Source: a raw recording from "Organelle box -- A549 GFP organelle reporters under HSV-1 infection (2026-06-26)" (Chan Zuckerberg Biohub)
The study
Live human A549 lung adenocarcinoma cells, each well carrying one GFP-tagged organelle marker, are left uninfected or infected with mCherry-tagged herpes simplex virus 1 at MOI 3 and imaged on a spinning-disk confocal.

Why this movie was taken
It is one of 32 infected fields with the H2BC21 marker (wells B2, C2), alongside 9 uninfected fields (well A2), collected as an organelle imaging set; it was not chosen for what it shows. Four panels of one field: top left, GFP-H2BC21 (chromatin), a maximum projection that may not span the cells' whole depth; top right, label-free phase reconstructed from brightfield, one plane; bottom left, the virus's mCherry, which fills infected cells, one plane; bottom right, Hoechst (DNA), one plane. 0.352 µm per pixel. Seven frames, at 0, 3, 6, 9, 12, 15 and 18 h after virus was added. Cells can move, divide or detach unseen between frames. Fluorescence is reduced in size and shown with gamma 0.7 at fixed contrast; the brightest parts can saturate. No correction for bleaching, drift or focus. Fields of one well may overlap and are not independent replicates.

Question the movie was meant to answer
No specific question is stated; in general, do chromatin, DNA stain, cell shape and viral mCherry change over 18 h after virus addition, and if so when and in which cells?

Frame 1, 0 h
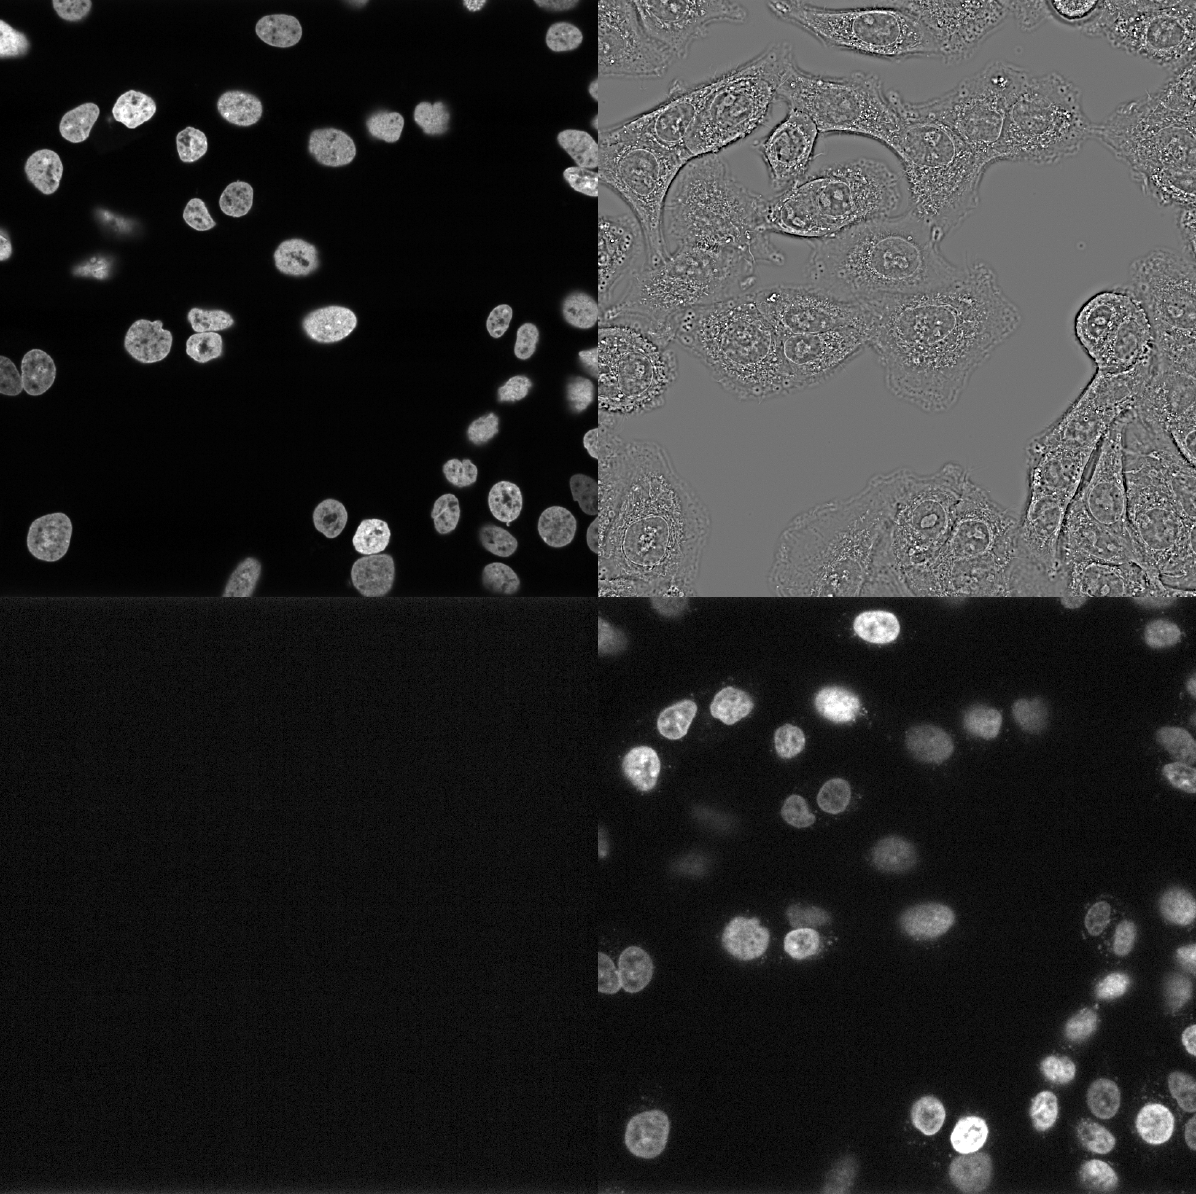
These A549 lung carcinoma cells are at the starting point of infection, with host chromatin still in its ordinary interphase arrangement. GFP-H2BC21 is a core histone built into nucleosomes, so its signal follows packaged DNA: it fills oval nuclei with a fine, uneven texture and leaves dark holes that match the nucleoli seen in phase. Hoechst, which binds DNA directly, marks the same nuclei. Its brightness differs between cells, probably through DNA content, dye uptake and how each nucleus sits in the single plane. The cells are mostly flat, with broad thin lamellae, joined in epithelial islands around bare substrate; a few are rounder, and no condensed mitotic plate is evident.

HSV-1 is known from other work to deliver its genome through nuclear pores, express genes in immediate-early, early and late waves, and replicate its DNA in nuclear compartments that enlarge and push host chromatin toward the nuclear edge. At MOI 3, about 95% of cells should receive at least one infectious particle if infection is random. The mCherry panel is at background, as expected before viral expression; it does not show which cells virus has reached. The experiment can now ask when each cell turns mCherry-positive, and whether its chromatin and shape change with it.

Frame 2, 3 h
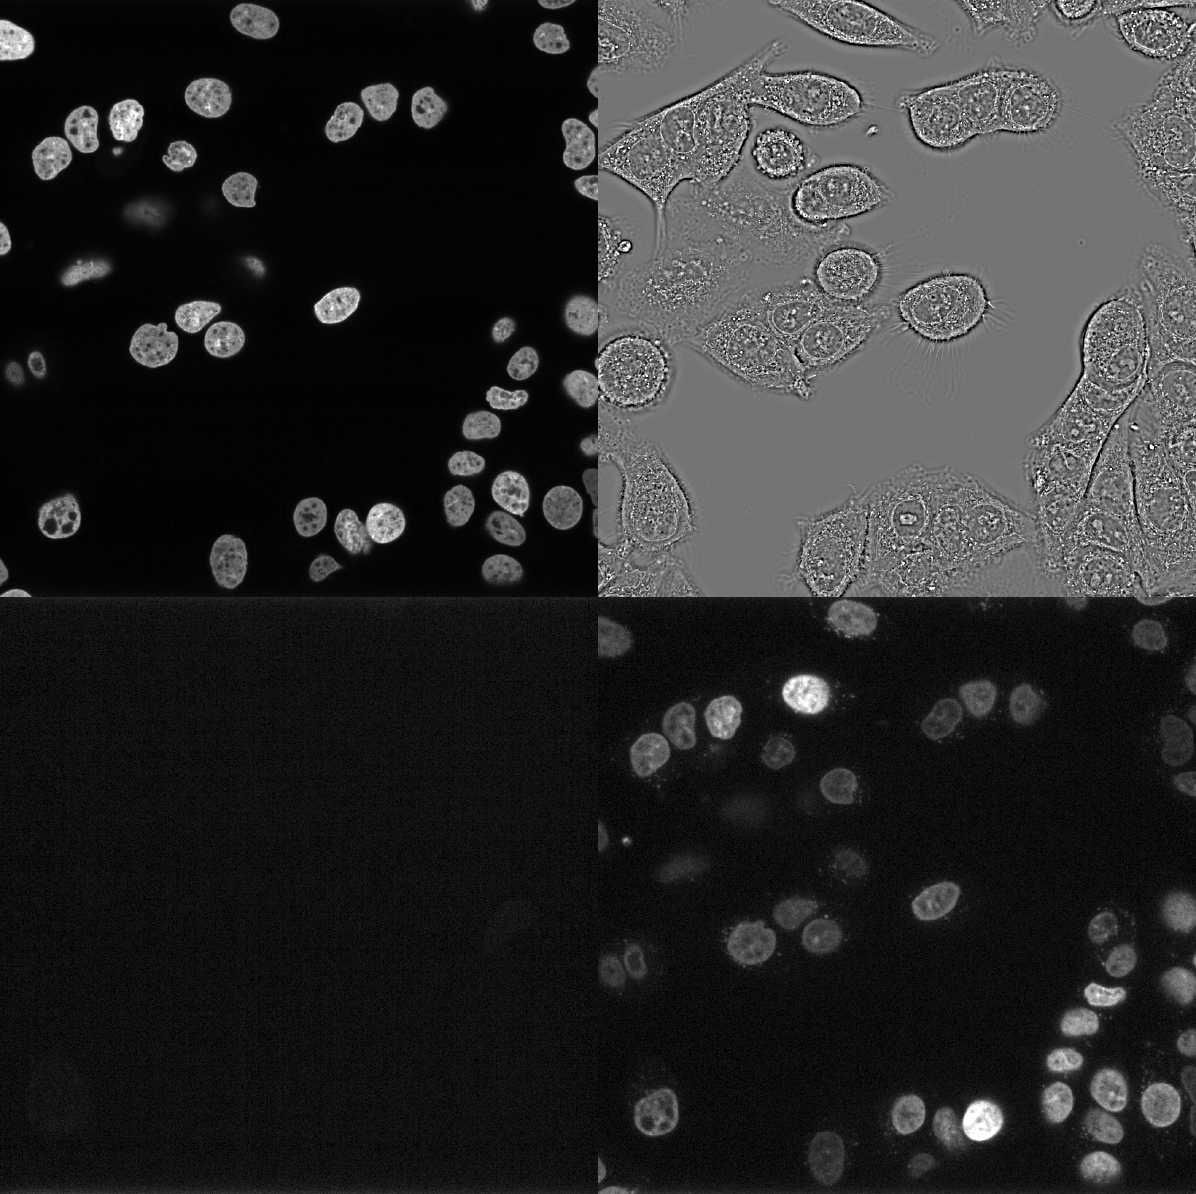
Infection is just becoming visible: mCherry rises barely above background in three cells, one at the lower left, one in the rounded two-cell knob atop the right-hand island and one cut by the top edge, so viral expression has probably begun there. In the lower-left cell, H2BC21 and Hoechst both now leave several large round voids, with chromatin squeezed between them and against the nuclear edge. Early viral replication compartments could do this, though nucleoli may account for some voids. A rounded cell at the left edge has one ring-shaped nucleus but no detectable mCherry. Many other nuclei show only small holes, which cannot be assigned to virus.

Meanwhile many cells pull in their lamellae, and several round up, widening the gaps in the central island; cell-covered area falls from about 70% to 61% of the field. Fine retraction fibres around some show that the edge withdrew while adhesions held. Their chromatin stays interphase-like, which argues against mitotic rounding. Most are mCherry-negative. In three uninfected fields the cells instead kept spreading over these 3 h, so retraction goes with the inoculum, probably as an early viral effect that precedes detectable reporter; handling is excluded only if the control well was mock-treated.

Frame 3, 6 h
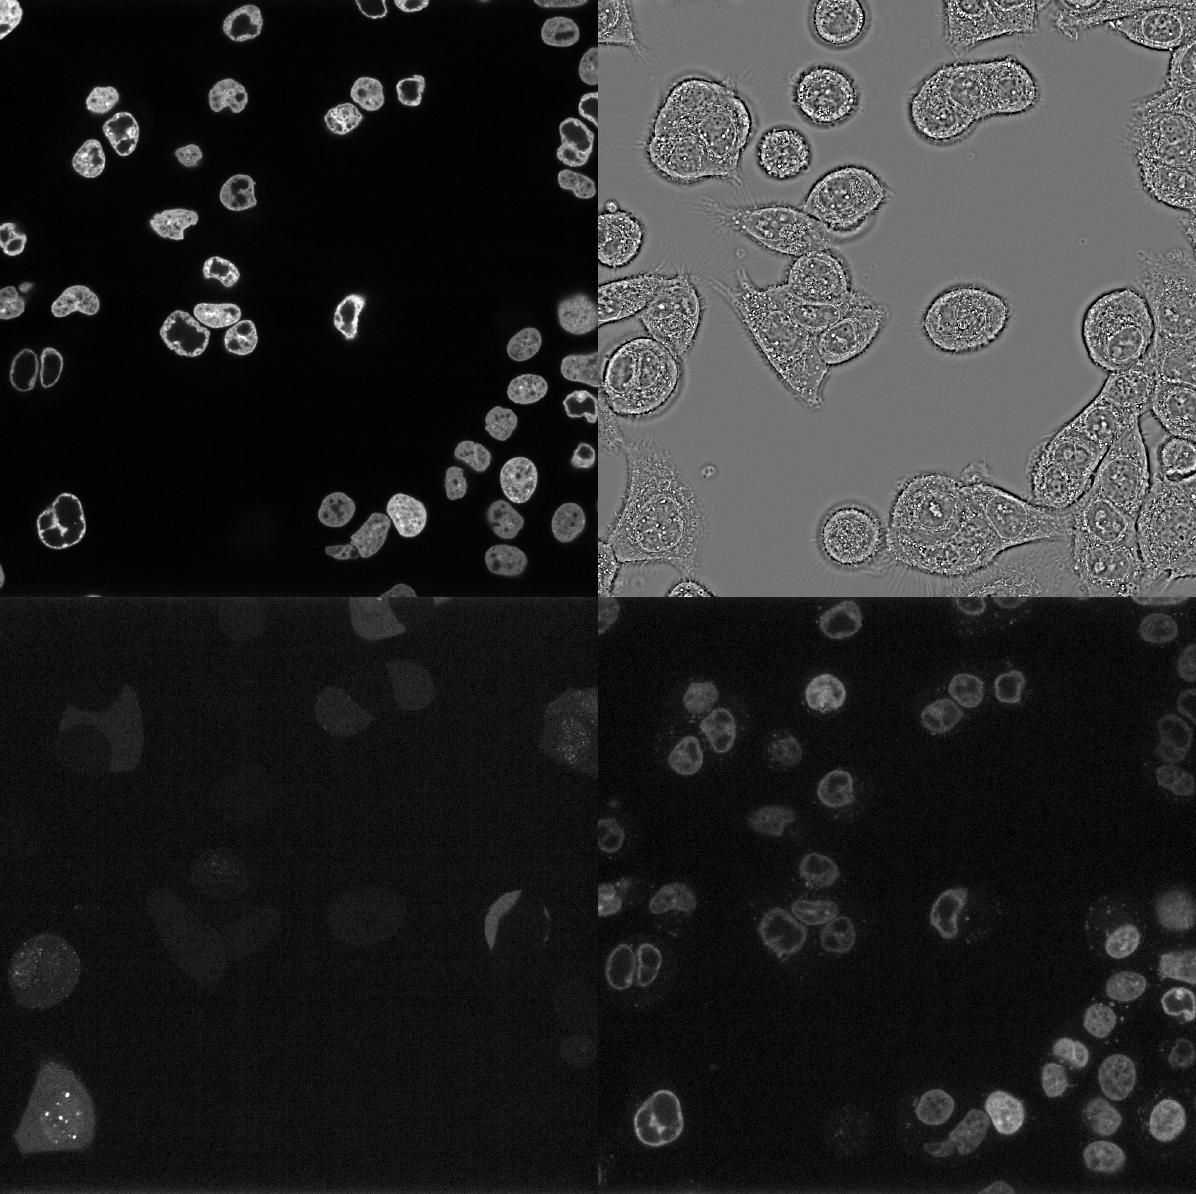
Infected nuclei are being taken over by viral replication compartments: large spaces low in both H2BC21 and Hoechst have opened in many, leaving host chromatin as clumps, septa and a rim at the nuclear edge. Loss of both signals fits displaced chromatin better than histones leaving DNA in place. In the lower-left cell the 3 h voids have expanded, the nucleus has enlarged and a thin rim remains, so those voids were probably viral.

mCherry now fills many more cells, still unequally, and that early cell has bright nuclear puncta, perhaps viral assemblies or reporter aggregates. In the three-cell cluster near the top, the two outer cells express mCherry and have disturbed chromatin, while the mCherry-negative middle cell looks ordinary. The lower-right island is mostly negative and intact, perhaps through later or missed infection.

Shape follows less closely. Two rounded cells in the upper left have little mCherry, while the advanced lower-left cell stays spread, so rounding alone does not report infection stage.

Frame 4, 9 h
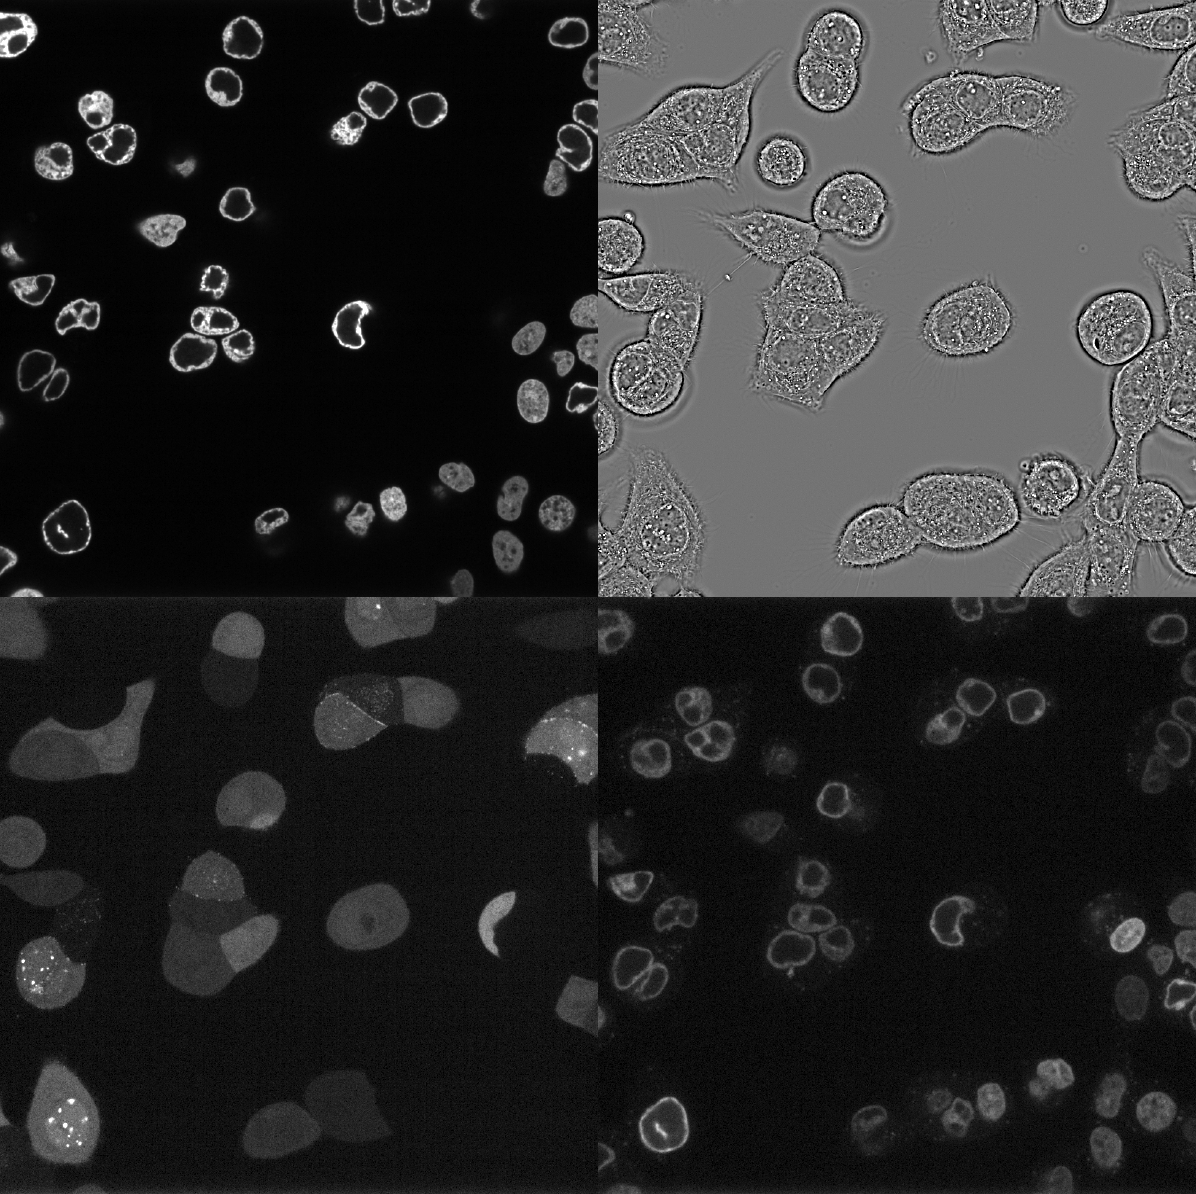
Viral replication compartments now dominate more than half of the nuclei. Scattered voids have largely merged into one large space, host chromatin is pressed into a thin H2BC21 and Hoechst rim, and several hollow nuclei are rounder and wider than at 6 h, though most only regain their earlier size. The lower-left nucleus keeps only a fragment of its septum.

In the three-cell cluster near the top, the middle nucleus went from ordinary to hollow in 3 h, yet its cell has only weak diffuse mCherry and fine puncta, far below both neighbours. Advanced chromatin displacement can therefore coincide with little reporter. Bright mCherry also lines its border with the left-hand neighbour, possibly virions gathering at the contact, though reporter aggregates or membrane signal would look similar.

mCherry has risen across most infected cells, with sharp steps between neighbours that argue against widespread fusion. At the bottom, two unequally bright mCherry-positive cells meet at a narrow neck, the dimmer one pressed against a negative cell. At the lower-right island's edge, weakly positive cells have rounded up and their nuclei are opening voids, supporting later infection there; deeper nuclei remain ordinary. The upper-left cluster has re-spread, so rounding is reversible despite infection.

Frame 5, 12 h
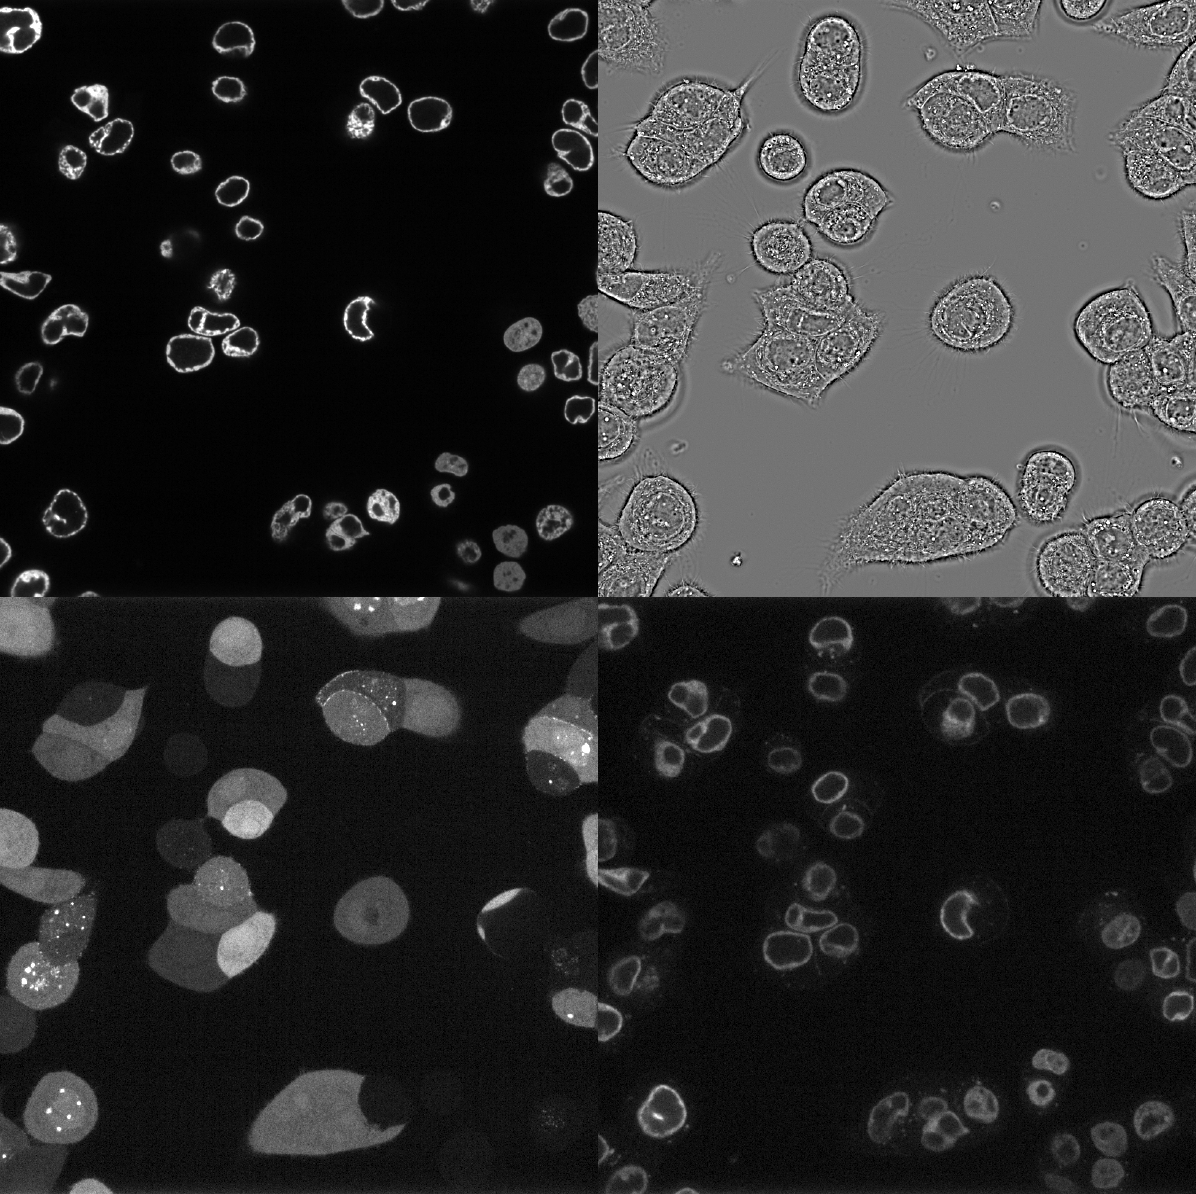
Infection is now spreading through the late-starting cells, while the early ones hold an advanced state. In the lower-left nucleus the chromatin rim and remnant septum persist and its outline has shrunk as the cell rounds, so the compartment is no longer visibly expanding; bright nuclear mCherry puncta remain. Near the lower-right island several nuclei have opened large voids; a few keep ordinary chromatin and little mCherry.

At the bottom, two infected cells appear to have fused. The brighter and dimmer mCherry-positive cells, joined by a narrow neck at 9 h, now form one body of even mCherry with no neck, holding at least three void-bearing nuclei; the negative neighbour stays sharply separate. Overlap of the cells would not readily equalise both. Fusion is rare in wild-type HSV-1 infection [PMC5962101], and sharp mCherry steps elsewhere argue that it stays local here.

The small rounded cell near the upper-left cluster now has a hollow nucleus but very faint mCherry, so strong reporter again lags. Above the central island, a spread cell with an ordinary nucleus at 9 h has rounded and turned faintly positive. In the three-cell cluster, the middle cell has gained larger puncta, and mCherry now also lines its outer edge; virions at the surface or labelled membrane could explain this.

The lower-left cell and upper-left cluster have contracted, probably as adhesion and cytoskeletal tension shift.

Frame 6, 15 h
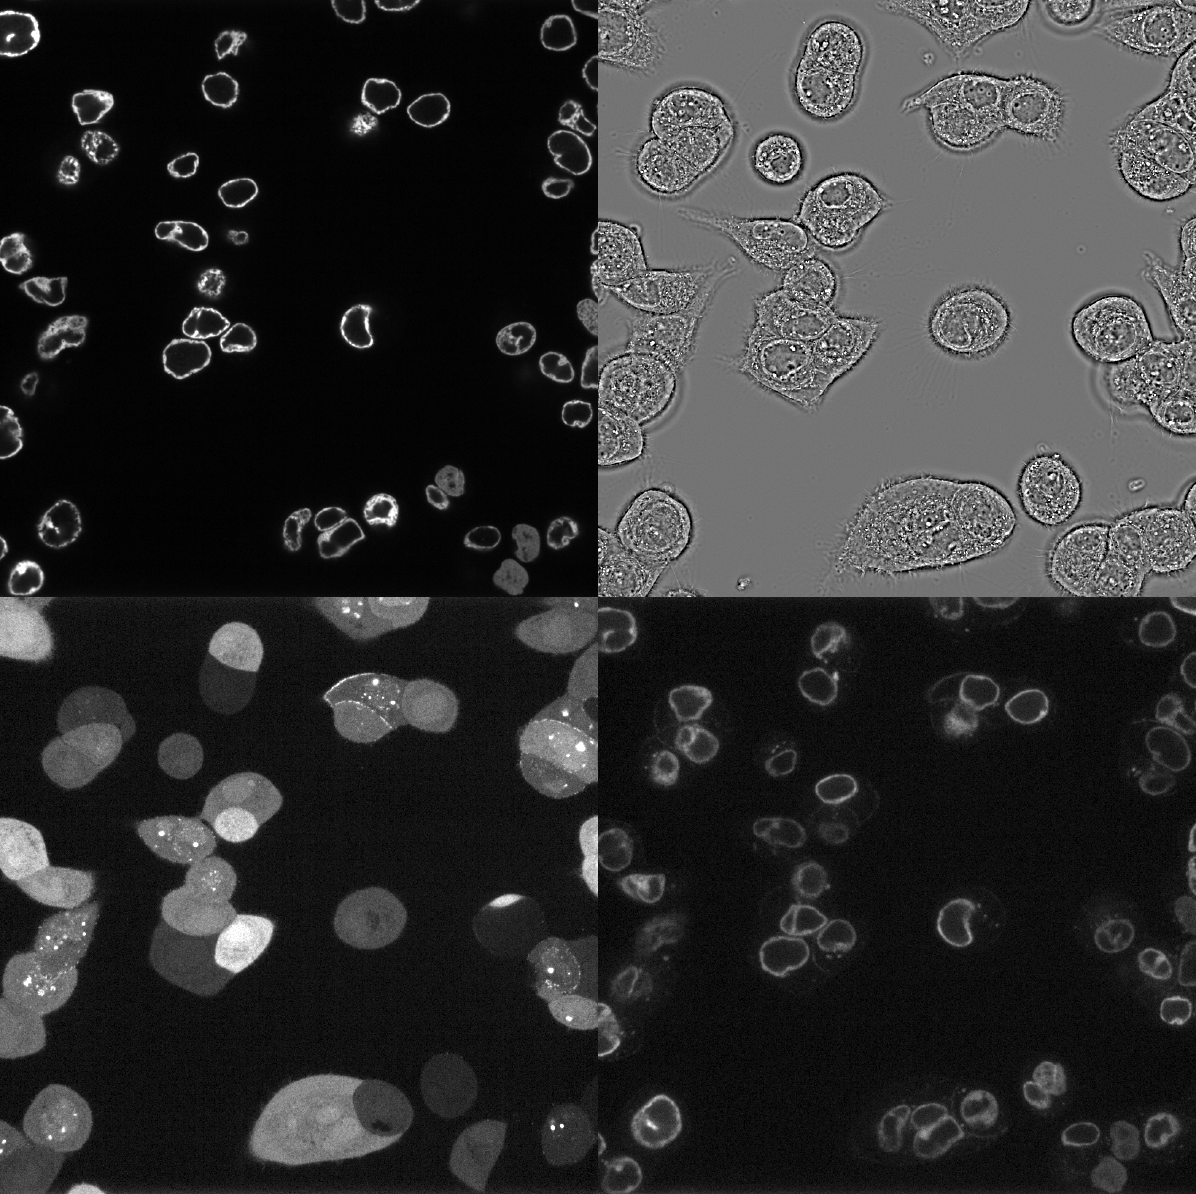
Infection is reaching most of the remaining late-starting cells. Around the right-hand and lower-right islands, two nuclei with ordinary chromatin at 12 h now have voids in H2BC21 and Hoechst, consistent with growing replication compartments, and faint cells there gain mCherry, as does the round, formerly negative cell pressed against the fused bottom cell. At least two nuclei still have evenly textured chromatin, so infection remains staggered. The small rounded cell near the upper-left cluster brightens, its strong reporter following its hollow nucleus.

Early cells mostly hold their advanced state, and the fused bottom cell keeps even mCherry around at least three hollow nuclei. The upper nucleus of the top pair, however, has crumpled into dense chromatin. Its cell keeps bright mCherry, arguing against gross membrane rupture; late nuclear damage is possible, or a tilted nucleus.

Cell shape still changes both ways. The upper-left cluster re-rounds, while the cell above the central island that rounded by 12 h spreads again and extends a process as its mCherry rises about fivefold in display brightness above background. Its nucleus, ordinary at 9 h and mostly out of view at 12 h, is now large and hollow, so its chromatin was displaced within those 6 h; re-spreading probably brought it back into the imaged depth.

